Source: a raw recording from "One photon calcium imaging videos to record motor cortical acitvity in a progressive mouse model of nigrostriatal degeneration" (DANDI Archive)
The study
MitoPark mice gradually lose nigrostriatal dopamine neurons. The authors repeatedly imaged primary motor cortex (M1), opposite the dominant paw, in MitoPark and control mice at several ages during a reach-to-grasp task.

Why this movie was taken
It is one of many sessions in that longitudinal collection, not chosen for its content: MitoPark mouse ncb2752, 18-week age point, sex not recorded. Viral CaMKII-GCaMP6f labels excitatory neurons and brightens as calcium rises; the file lists layer 5 corticospinal cells. A head-mounted one-photon microscope views M1 from the side through a prism lens in the freely moving mouse. Left: fluorescence with out-of-focus glow; any vessels look dark. Right: local dF/F of the same field, field-wide changes removed, zeroed at each pixel's 25th percentile, black -0.5% to white +6.3%; vessel edges can also show with motion. The clip is 59.45 s from a longer session (raw frames 3626-4822 of 25727, 20 Hz); 7 raw frames are averaged per frame, about 0.35 s, so fast events are blurred. No motion or bleaching correction was applied here. Reach times and scale are not given; orientation may be rotated or mirrored.

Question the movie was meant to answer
What activity do M1 neurons show, where and when, in a MitoPark mouse at this age during a reach-to-grasp session?

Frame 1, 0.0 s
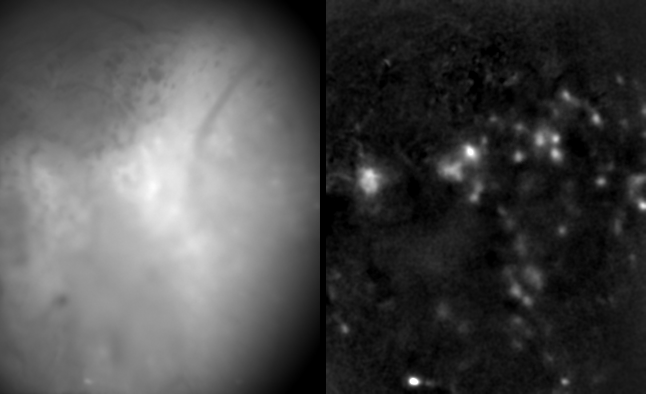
Excitatory neurons of the primary motor cortex carry GCaMP6f here, and the file lists them as layer 5 corticospinal cells, whose axons descend to the spinal cord. In M1 generally, such cells integrate input from other cortical areas, thalamus and local circuits. When they fire, calcium enters through voltage-gated channels and GCaMP6f brightens, then fades over several hundred milliseconds, so each signal is a smoothed record of spiking. Dopamine normally tunes this output, mainly through basal ganglia loops and partly through direct midbrain input to M1, which is needed for learning motor skills (PMC3791680). In MitoPark mice, mitochondrial failure gradually kills dopamine neurons, and striatal dopamine release is already impaired at 16 to 20 weeks (PMC6940785), so the session asks which M1 cells are active, and when, as that support declines.

The population is already active but sparsely so: a few dozen compact, soma-sized sites stand above their own baselines, while most of the labelled tissue stays quiet. Several active sites sit close together beside the brightest tissue and near a dark, probable vessel; others are scattered. The broader, softer patches are probably out-of-focus cells or overlapping neurites. Shared activity could reflect movement or ongoing network drive, but one frame without reach times cannot distinguish them.

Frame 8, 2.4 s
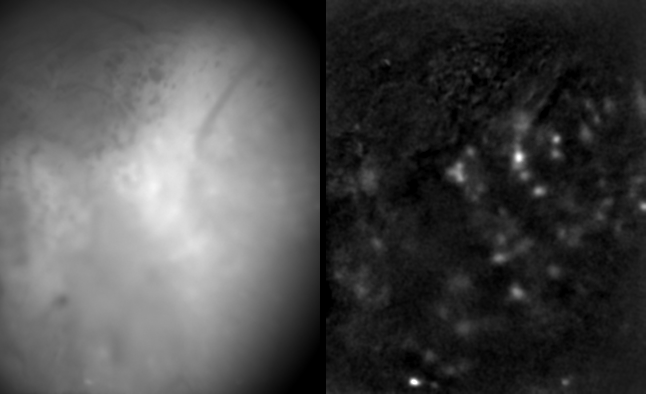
Activity passes from one subset of excitatory neurons to another as the population as a whole thins out: strongly active compact sites drop from about eighteen to ten. The broad patch far from the vessel and the upper member of the central cluster are strongest in the first 0.3 s, then sink over about two seconds. That is slower than GCaMP6f decay after a brief burst, so their firing probably tapers rather than stopping at once. Meanwhile a cell near the vessel's end brightens by 1.4 s and peaks around 2.1 s; two neighbours join it, the farther one still rising as others fade.

Such staggered turnover fits cells receiving different inputs or representing different phases of behaviour, but without reach times neither can be assigned. The site at the lower edge stays bright throughout, suggesting sustained firing or slow calcium clearance. At 2.4 s paired vessel edges indicate tissue motion, so neither the thin streak rising from the brightest cell nor the haze beside the vessel is secure evidence of dendritic or somatic firing.

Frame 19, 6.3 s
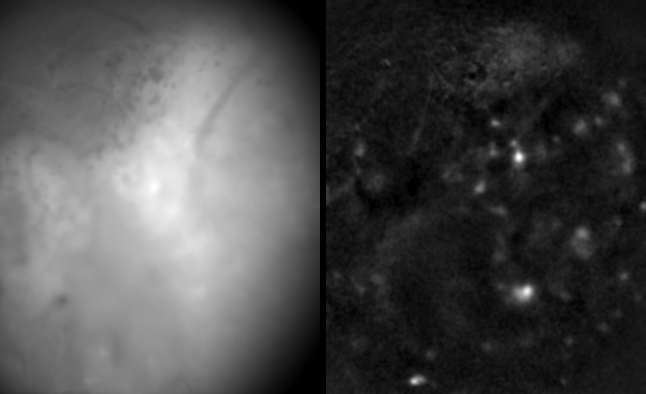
Activity keeps changing hands among the excitatory neurons, but some cells are re-engaged instead of firing once. The cell at the vessel's end dims from 2.4 s to a low near 5 s. Meanwhile a site just below it is briefly the brighter of the two from 3.1 to 3.8 s and the neighbour just above peaks near 4.9 s; the vessel-end cell then brightens again by 6.3 s as that upper neighbour fades. The recovery comes after the tissue shift, which is largest from 3.1 to 3.8 s and over by about 4.5 s, so renewed calcium entry from a second bout of spiking is likely. The lower site's brief lead falls inside the shift and is less secure.

Farther from the vessel, another site peaks near 4.2 s; the signal then spreads sideways and is strongest just beside it at 6.3 s, probably because an adjacent neuron takes over. A group on the opposite side of the field rises and falls within about two seconds, while cells beyond the vessel become active later. Neighbours with different timing argue against one shared drive. The diffuse patch that has brightened near the top could be neuropil or out-of-focus cells.

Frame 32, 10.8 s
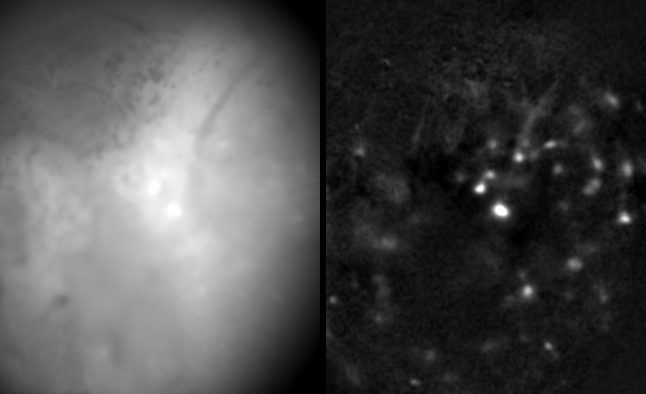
The neuron beyond the central cluster, farther from the vessel, builds up its output over several seconds: barely active at 6.3 s, it climbs to become the strongest cell by 10.8 s and now stands out in the raw fluorescence. Such a rise implies continuing and probably increasing spiking, with calcium entering faster than it is cleared. Meanwhile the cell at the vessel's end stays strong until about 9.4 s, then declines. Between them, a neighbour peaks near 8.4 s, sags by 10.1 s and recovers, so overlapping bouts fit better than a simple relay.

The cell farther out fades, then re-engages at 9.4 s. The lower-edge cell has mostly faded, so its long activity was a finite episode. Several cells beyond the vessel are active together by 10.8 s, perhaps sharing input. The vessel itself turns from dark to bright, probably through tissue motion or changed blood volume, so the streak along it is not secure dendritic calcium.

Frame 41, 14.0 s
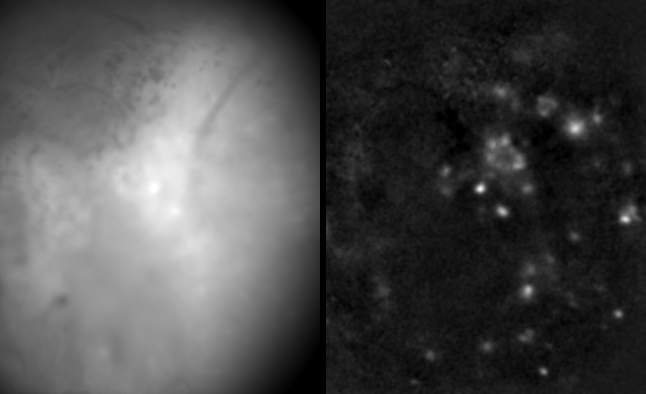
The active set turns over again. The strongest neuron stays intense until about 11.5 s, then fades over more than two seconds, so its spiking probably tapers off, because calcium clearance after an abrupt stop should be faster. As it wanes, a different neuron lights up just below the earlier vessel-end cell, strong from 11.9 to 12.9 s; it lies almost one cell-width from that cell while other sites keep their places, so this is a handover between neighbours and not a renewed bout. The cell well below the cluster peaks in the same window. The neuron between the vessel's end and the fading cell keeps firing, dimming only late. A hazy arc along the vessel also brightens from 11.2 s, before any tissue shift, probably neuropil or out-of-focus cells. Most cells beyond the vessel have already quieted by 11.9 s, although one near the field's edge persists.

The tissue shifts from 12.3 to 12.9 s, perhaps with movement of the animal, so fine streaks then are not secure activity. After it settles, a new cell beyond the vessel brightens between 13.3 and 14.0 s, and a lumpy ring appears around the vessel-end site. The ring is much wider than the other soma-sized sites, so it is probably several neighbouring cells or processes becoming active together, or a defocused neuron.

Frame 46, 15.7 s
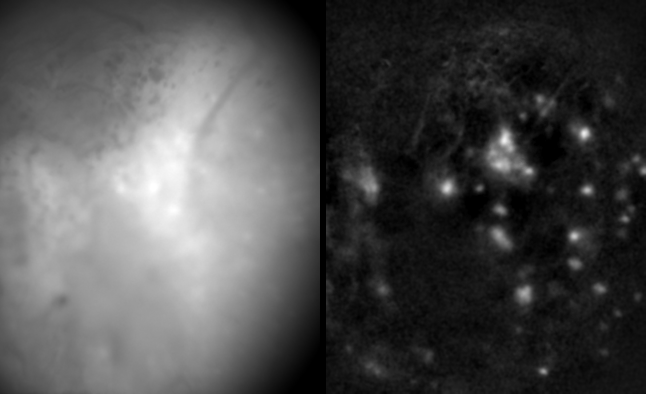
Activity recruits a wider set of neurons, and the change is again staggered. The two compact cells of the central cluster fade steadily, while a cell farther from the vessel brightens from 14.7 s and is strong by 15.4 s. Beyond the vessel, one site climbs quickly by 14.7 s, a neighbour joins it by 15.0 s and another cell by 15.4 s. Near the vessel, a bright cell wanes as one just beside it takes over; both are visible at 15.0 s, so tissue shift alone does not explain the handover.

The ring at the vessel's end weakens slightly until about 15.0 s, then fills in and intensifies by 15.7 s. Its parts brighten unequally, which favours several closely packed neurons or processes over one defocused cell; they may share input. The opposite side of the field gains a diffuse patch, probably out-of-focus cells. Thin streaks and vessel edges return, so motion may contribute to the finer detail.

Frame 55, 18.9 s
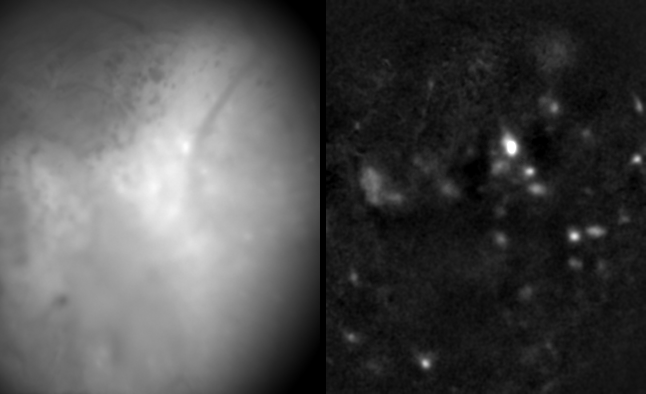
The co-active group at the vessel's end breaks up, and one of its neurons comes to dominate. The group is strongest near 16.1 s, when activity across the field is also at its widest; by 16.8 s its upper cell has surged past the display limit and soon stands out in the raw fluorescence, while the rest of the ring sinks over the next two seconds. This divergence strengthens the case for several packed neurons over one defocused cell. The dominant cell is brightest near 17 s in the raw fluorescence, then eases but remains intense at 18.9 s, so it is probably still spiking at a lower rate.

At the group's edge, one neuron brightens by 18.2 s, while its neighbour peaks near 16.8 s, fades and partly recovers. Elsewhere the population thins: the cell farther from the vessel and the one well below the cluster fade gradually. Beyond the vessel, one cell stays active throughout and another beside it strengthens, while a third peaks near 17.5 s. A lower-edge cell becomes clearly active only by 18.9 s. These differing time courses suggest inputs that overlap only briefly; whether that marks a movement remains unknown.

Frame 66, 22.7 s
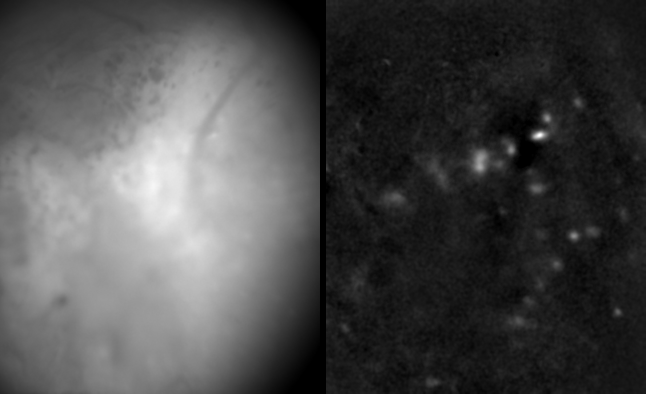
The dominant neuron at the vessel's end winds down, and activity passes to other cells around it as the whole population thins, from about twelve strongly active compact sites to five. The dominant cell stays intense until 20.3 s, then sinks over more than two seconds, so its spiking probably tapers. A neighbour already active at 18.9 s surges to its peak by 19.6 s, holds near it until 21.0 s and then fades, while the smaller cell between them dims early. Another member of the old ring re-engages near 20.3 s, then wanes.

Tissue shift is strong from 20.3 to 21.3 s, so the streak along the vessel then is not secure activity. After it settles, two compact cells beside the vessel stand out by 22.0 s, one much stronger by 22.7 s, and a clump in the brightest tissue also intensifies, probably several neurons. The dark zone beside these cells may reflect background subtraction and is not evidence of inhibition.

The lower-edge cell's bout is brief, whereas the brightest cell beyond the vessel declines only gradually. A loose string of weaker cells appears below it by 22.7 s, perhaps sharing input.

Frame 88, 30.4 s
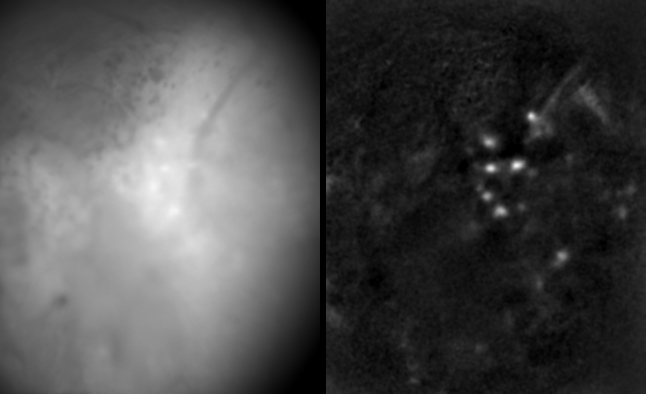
The excitatory neurons near the vessel briefly assemble a local co-active group, then narrow to a few strong cells, while the rest of the field stays quiet. First, the cell beside the vessel that led at 22.7 s dims, while a tight cluster beyond the vessel's far end is strong at 24.1 s and fades over the next two to three seconds. Activity then shifts within the brightest tissue, from a loose row of cells at 25.2 s to an arc of about nine by 28.0 s.

Several arc cells were already active at 26.6 s, so recruitment is staggered, and their fixed positions argue for spiking over tissue shift. Shared input is plausible, but the cells leave separately: the upper and lower ones persist, others fade by 30.4 s, and two strong neighbours appear inside the arc. Some now stand out in raw fluorescence, implying substantial calcium entry.

The vessel streak and oblique band beyond it, present from 28.0 s, probably reflect shifted tissue or blood volume, but a compact spot at the streak's near end grows from 29.0 s to 30.4 s and is probably another neuron. A site farther below fires near 27 s, dips, and is active again from 29.0 s.

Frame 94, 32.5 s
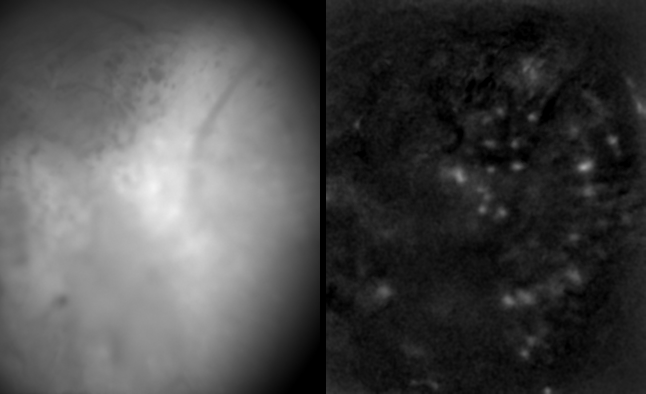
The co-active group near the vessel winds down, and activity spreads to neurons elsewhere in the field. The two strong neighbours inside the arc and the arc's upper cells dim over about two seconds, the inner one nearer the vessel more slowly, so their spiking probably tapers at different rates. Turnover continues within the group: a small cell at the arc's lower end joins by 31.5 s, and another brightens on its outer flank and is strongest at 32.2 to 32.5 s.

Beyond the vessel, a compact neuron emerges by 31.8 s and peaks near 32.2 s. Far below, the previously active cell fades as a row of sites builds up from 31.8 s, most clearly at 32.5 s, perhaps sharing input.

The vessel streak vanishes after 31.5 s and turns dark, so tissue shifts as these cells appear. The animal may be moving, but defocus could exaggerate the dimming, and the spot on the oblique band is not secure activity.

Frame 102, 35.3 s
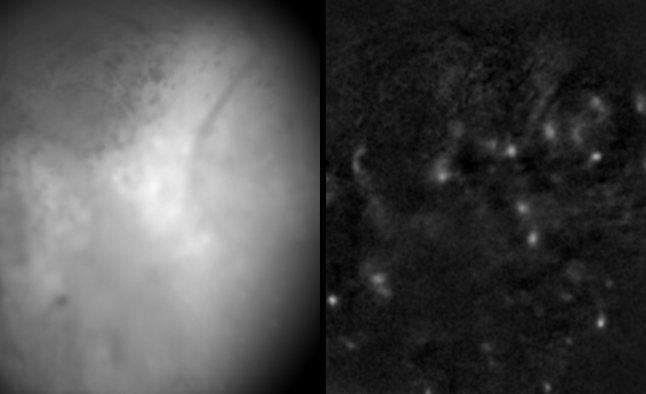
Activity drains from the remaining arc cells and passes to a few separate neurons. The arc's upper and lower members fade by about 33.9 s, while a compact cell on its outer flank surges from 33.6 s, is brightest at 33.9 to 34.3 s and is clearly weaker by 35.0 s, suggesting a short bout of stronger spiking. Its upward plume joins a curved edge that appears as the tissue shifts, so it is not secure dendritic calcium.

The row far below also breaks up: most members dim while a close pair at one end peaks near 33.6 to 33.9 s, so any shared input did not hold them together. Inside the arc, one cell gives way to its neighbour by 35.0 s; a nearby cell beyond the vessel keeps its position, favouring a true handover over tissue shift. Below the arc, one neuron climbs from 34.3 s to strong activity by 35.0 s, and a second joins at 35.3 s. Without reach times, this turnover cannot be tied to movement.

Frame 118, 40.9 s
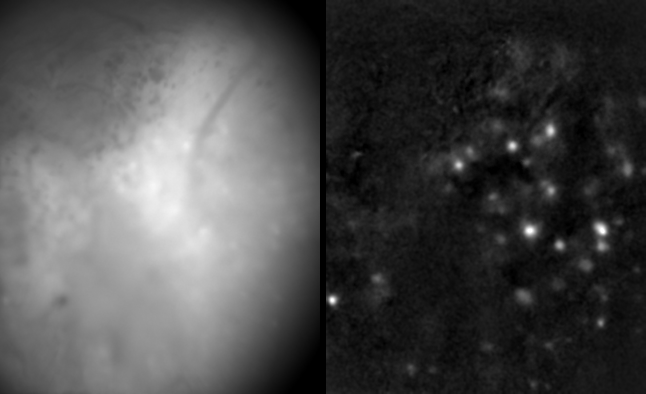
The excitatory neurons below the arc assemble a new co-active group, which thins before activity concentrates in a few intensely active cells. A tight cluster beyond the vessel, near the pair that fired around 33.9 s, is absent at 35.3 s, strong by 36.4 s and breaks up by 38.1 s, when a different cell beside it peaks. An elongated site farther below, perhaps two adjacent cells, appears by 37.8 s and has nearly gone by 39.2 s.

Leadership then passes along the vessel. A neuron in the brightest tissue builds from 36.8 s, is the strongest cell by 37.8 s and peaks near 38.5 s. As it declines, a neuron at the vessel's end that had fired at 36.4 s surges from weak at 38.1 s to near the display limit by 38.8 s and stays there past 39.9 s, standing out in raw fluorescence, which implies a dense spiking bout. It has eased by 40.9 s. Below it, a site that looks lobed at 38.1 s sharpens into one saturated cell. It lies slightly off the neuron active at 35.3 s while other cells keep their positions, so a neighbour has probably taken over. On the far side of the vessel, another pair builds more slowly, strongest at 40.9 s, and a cell at the opposite edge re-engages by 39.9 s. These overlapping ramps could reflect shared drive with different local gains, but no reach can be assigned.

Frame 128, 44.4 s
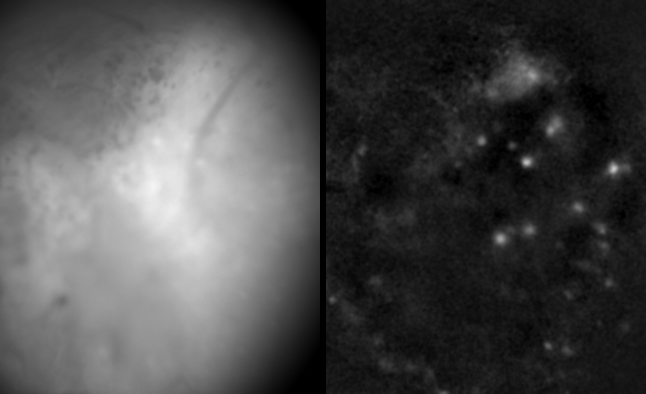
Brief and sustained bouts overlap as the excitatory neurons near the vessel hand on activity again, and then most of the population falls quiet. Two cells that are weak at 40.9 s surge by 41.6 s. One, in the brightest tissue, halves within about 0.7 s and is nearly gone by 43.4 s, about what GCaMP6f clearance after a short burst would give. The other, at the vessel's end, stays near the display limit until 43.4 s and stands out in raw fluorescence, so it probably keeps spiking. A neighbour below the brief cell peaks near 42.7 s and persists, while the saturated cell beside it and the pair beyond the vessel fade gradually. A cell beside the vessel peaks near 41.3 s, and a few arc cells join at 41.6 to 42.0 s, then weaken. Active compact sites drop from about sixteen at 42.0 s to six at 44.1 s, so shared drive may have waned.

By 44.4 s, two compact cells beyond the vessel brighten as a broad patch builds near the top from 43.4 s. Its softness suggests out-of-focus neurons or active neuropil. The vessel streak flips from bright to dark at 42.0 to 42.7 s, so tissue shift or defocus may contribute to the patch, although compact cells keep their positions.

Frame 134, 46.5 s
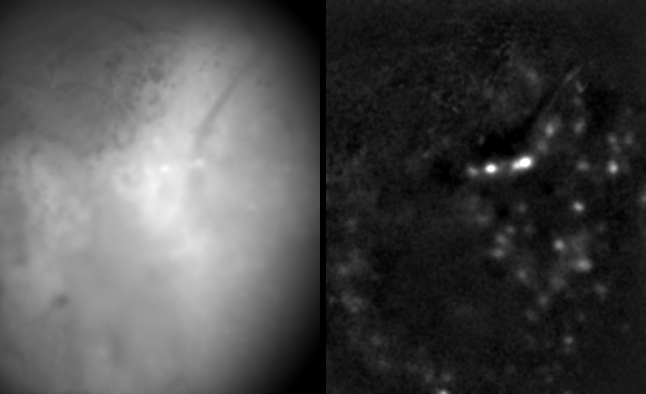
Activity in the excitatory neurons converges on a tight row at the vessel's end while the earlier bouts wind down. The vessel-end cell, dimming until 45.5 s, surges again by 45.8 s with neighbours along the row. The outermost neighbour peaks first and weakens, while the middle one climbs from weak to the display limit by 46.5 s. Both dominant sites stand out in raw fluorescence, so dense spiking is likely. Shared input may recruit the row, but its members clearly follow different courses.

Before this, two cells beyond the vessel peak near 45.1 to 45.5 s and then decline, and the pair below the row grows into a cluster of about four whose lowest member peaks last. From 46.2 s many weaker cells appear beyond and below the vessel, a wider, modest recruitment.

The vessel edge sharpens at 45.8 s, so tissue shift may exaggerate the row's onset and the dark zone beside it, although other compact cells keep their positions. The broad patch starts fading by 45.1 s, before that edge appears, so its decline is probably at least partly neural.

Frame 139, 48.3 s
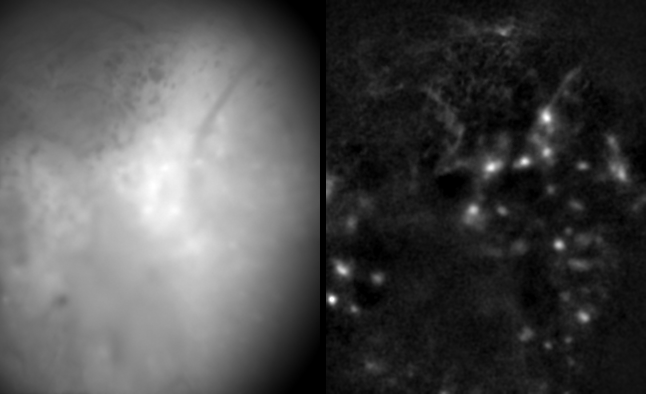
The excitatory neurons widen their activity beyond the row at the vessel's end, and two new local groups each narrow to a dominant cell. Below the row, a diffuse glow at 46.9 s resolves into several sites by 47.2 s; one then dominates, peaking near 47.9 s while its companions fade. Along the vessel's far side, a lumpy group fills in from 46.9 s, its upper member leading by 47.9 s and a lower one joining at 48.3 s. Recruitment followed by divergence suggests shared input with different local drive or excitability, perhaps sharpened by inhibition, which is not imaged here.

The row's two dominant cells dim gradually, so their spiking probably tapers. An elongated site beyond the vessel peaks near 47.2 s and fades, while a cell below it strengthens. On the opposite side of the field, a few compact cells emerge by 47.2 s and mostly strengthen.

Tissue edges sharpen from 47.9 s, so the vessel streak, the fine mesh and the smeared pair at the far edge are not secure activity, but both groups began earlier.

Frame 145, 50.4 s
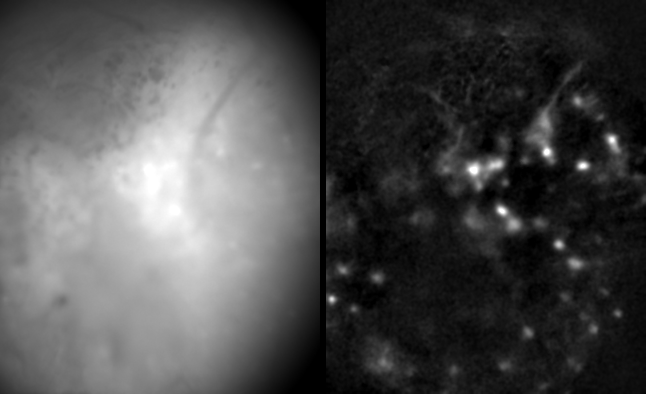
Excitatory neurons within each local group hand activity to close neighbours, and a fresh set is recruited at the end. Along the vessel's far side, the upper cell fades after 48.6 s as the lower one climbs, leading from 49.0 s and staying intense until 50.0 s. Below the row, the dominant cell sinks into a soft glow while its companion strengthens, and another site joins beside it by 50.4 s. Such offsets suggest neighbours are driven at different times or reach threshold differently.

Far below, one cell peaks near 49.0 to 49.3 s and is weak by 50.0 s, a short bout, whereas the opposite-side cells decline gradually. From 50.0 s, cells in the brightest tissue join the row, and one reaches the display limit. Beyond the vessel, a cell that had nearly faded re-engages.

The smeared pair's upper member sharpens into a strong compact site in the same place, so it is probably a neuron after all. The persistent vessel streak and wedge of haze remain insecure, since tissue shift could produce them.

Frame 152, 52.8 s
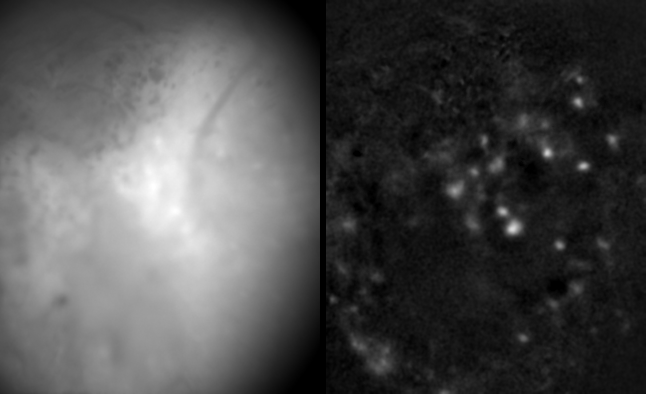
The excitatory population stays widely active until about 51.4 s, then quiets quickly, with only a few late recruits: strongly active compact sites fall from about twenty to ten. Cells beyond the vessel peak together near 50.7 to 51.1 s and then sink over about 1.5 seconds, and most lower-edge cells are weak by 52.1 s. The saturated cell in the brightest tissue leaves sooner, already dim by 51.8 s, as a short burst would. Below the row, one neuron stays strong until 51.4 s, then wanes as its neighbour, already climbing, peaks at 51.4 to 51.8 s and is left as the field's strongest cell by 52.8 s, so local handover continues within the overall decline. On the vessel's far side, the lower cell fires a second bout, strongest near 51.4 to 51.8 s.

The vessel streak and fine mesh largely vanish between 51.1 and 51.8 s, so returning tissue position or focus may exaggerate that drop. Cells keep dimming afterwards at different rates, favouring a real fall in spiking, perhaps as shared drive wanes. Beside the vessel, a compact site within the haze lights up at 50.7 s and fades, probably a neuron re-engaging. By 52.5 s a softer site grows beside the brightest tissue. The round dark spot at 52.8 s is not evidence of inhibition.

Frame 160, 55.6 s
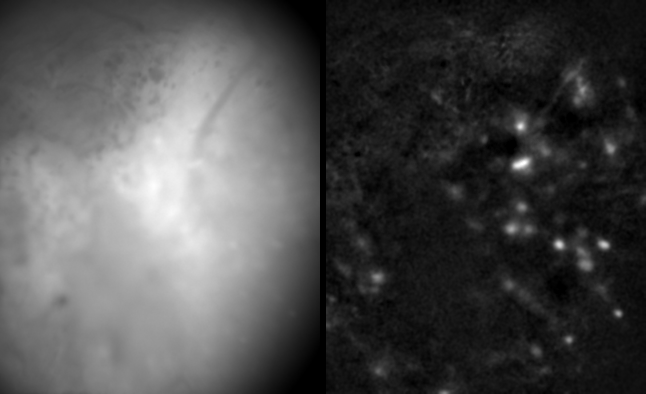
The lull proves brief: activity leaves the brightest tissue, and excitatory neurons beyond and at the end of the vessel are recruited in steps. Below the vessel, two compact cells that are weak at 53.2 s surge by 53.9 s with a lumpy group between them, and remain strong through 55.6 s, so spiking is probably sustained. An elongated site at the vessel's end follows, appearing by 54.2 s and saturating by 54.6 s. It also stands out in raw fluorescence; it may be two touching cells or one obliquely viewed soma. A cell beside the vessel joins last, strong only at 55.6 s. The previous leader dims after 53.2 s into a weaker pair with its neighbour, while the soft site beside the brightest tissue fades.

Curved edges and the vessel streak appear from 53.9 s with only a slight displacement of the field, so a change of focus or blood volume may contribute to them, but the elongated site stays bright as they recede, favouring real calcium entry. On the opposite side, a small group strengthens by 55.3 s. The faint oblique line below the vessel at 55.6 s could be a dendrite or motion.

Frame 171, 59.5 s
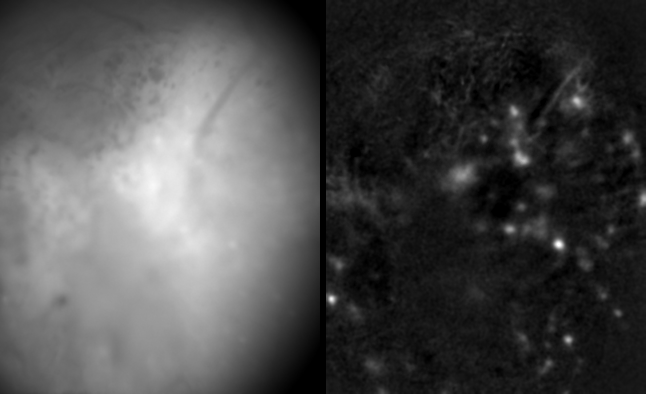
The recruited excitatory neurons follow separate courses, and the clip ends with activity still changing hands. The elongated site at the vessel's end is most intense from 56.3 to 57.0 s, then dims into a lobed remnant. Its brightest part moves toward one end while nearby cells hold position, favouring two touching neurons. Across the brightest tissue, another cell surges to saturation by 57.0 s and is nearly gone by 59.5 s, a short bout. The two compact cells below the vessel diverge: one fades by 58.8 s, the other strengthens, so any shared drive did not hold them together.

Beside the vessel, the fading late recruit is replaced by an adjacent site by 58.8 s. A broad patch then grows beside the brightest tissue, probably out-of-focus neurons, though sharpening vessel edges mean motion may contribute. Overall, M1 output here is sparse, staggered and repeatedly re-engaged; without reach times or a control, neither behaviour nor dopamine loss can be credited.

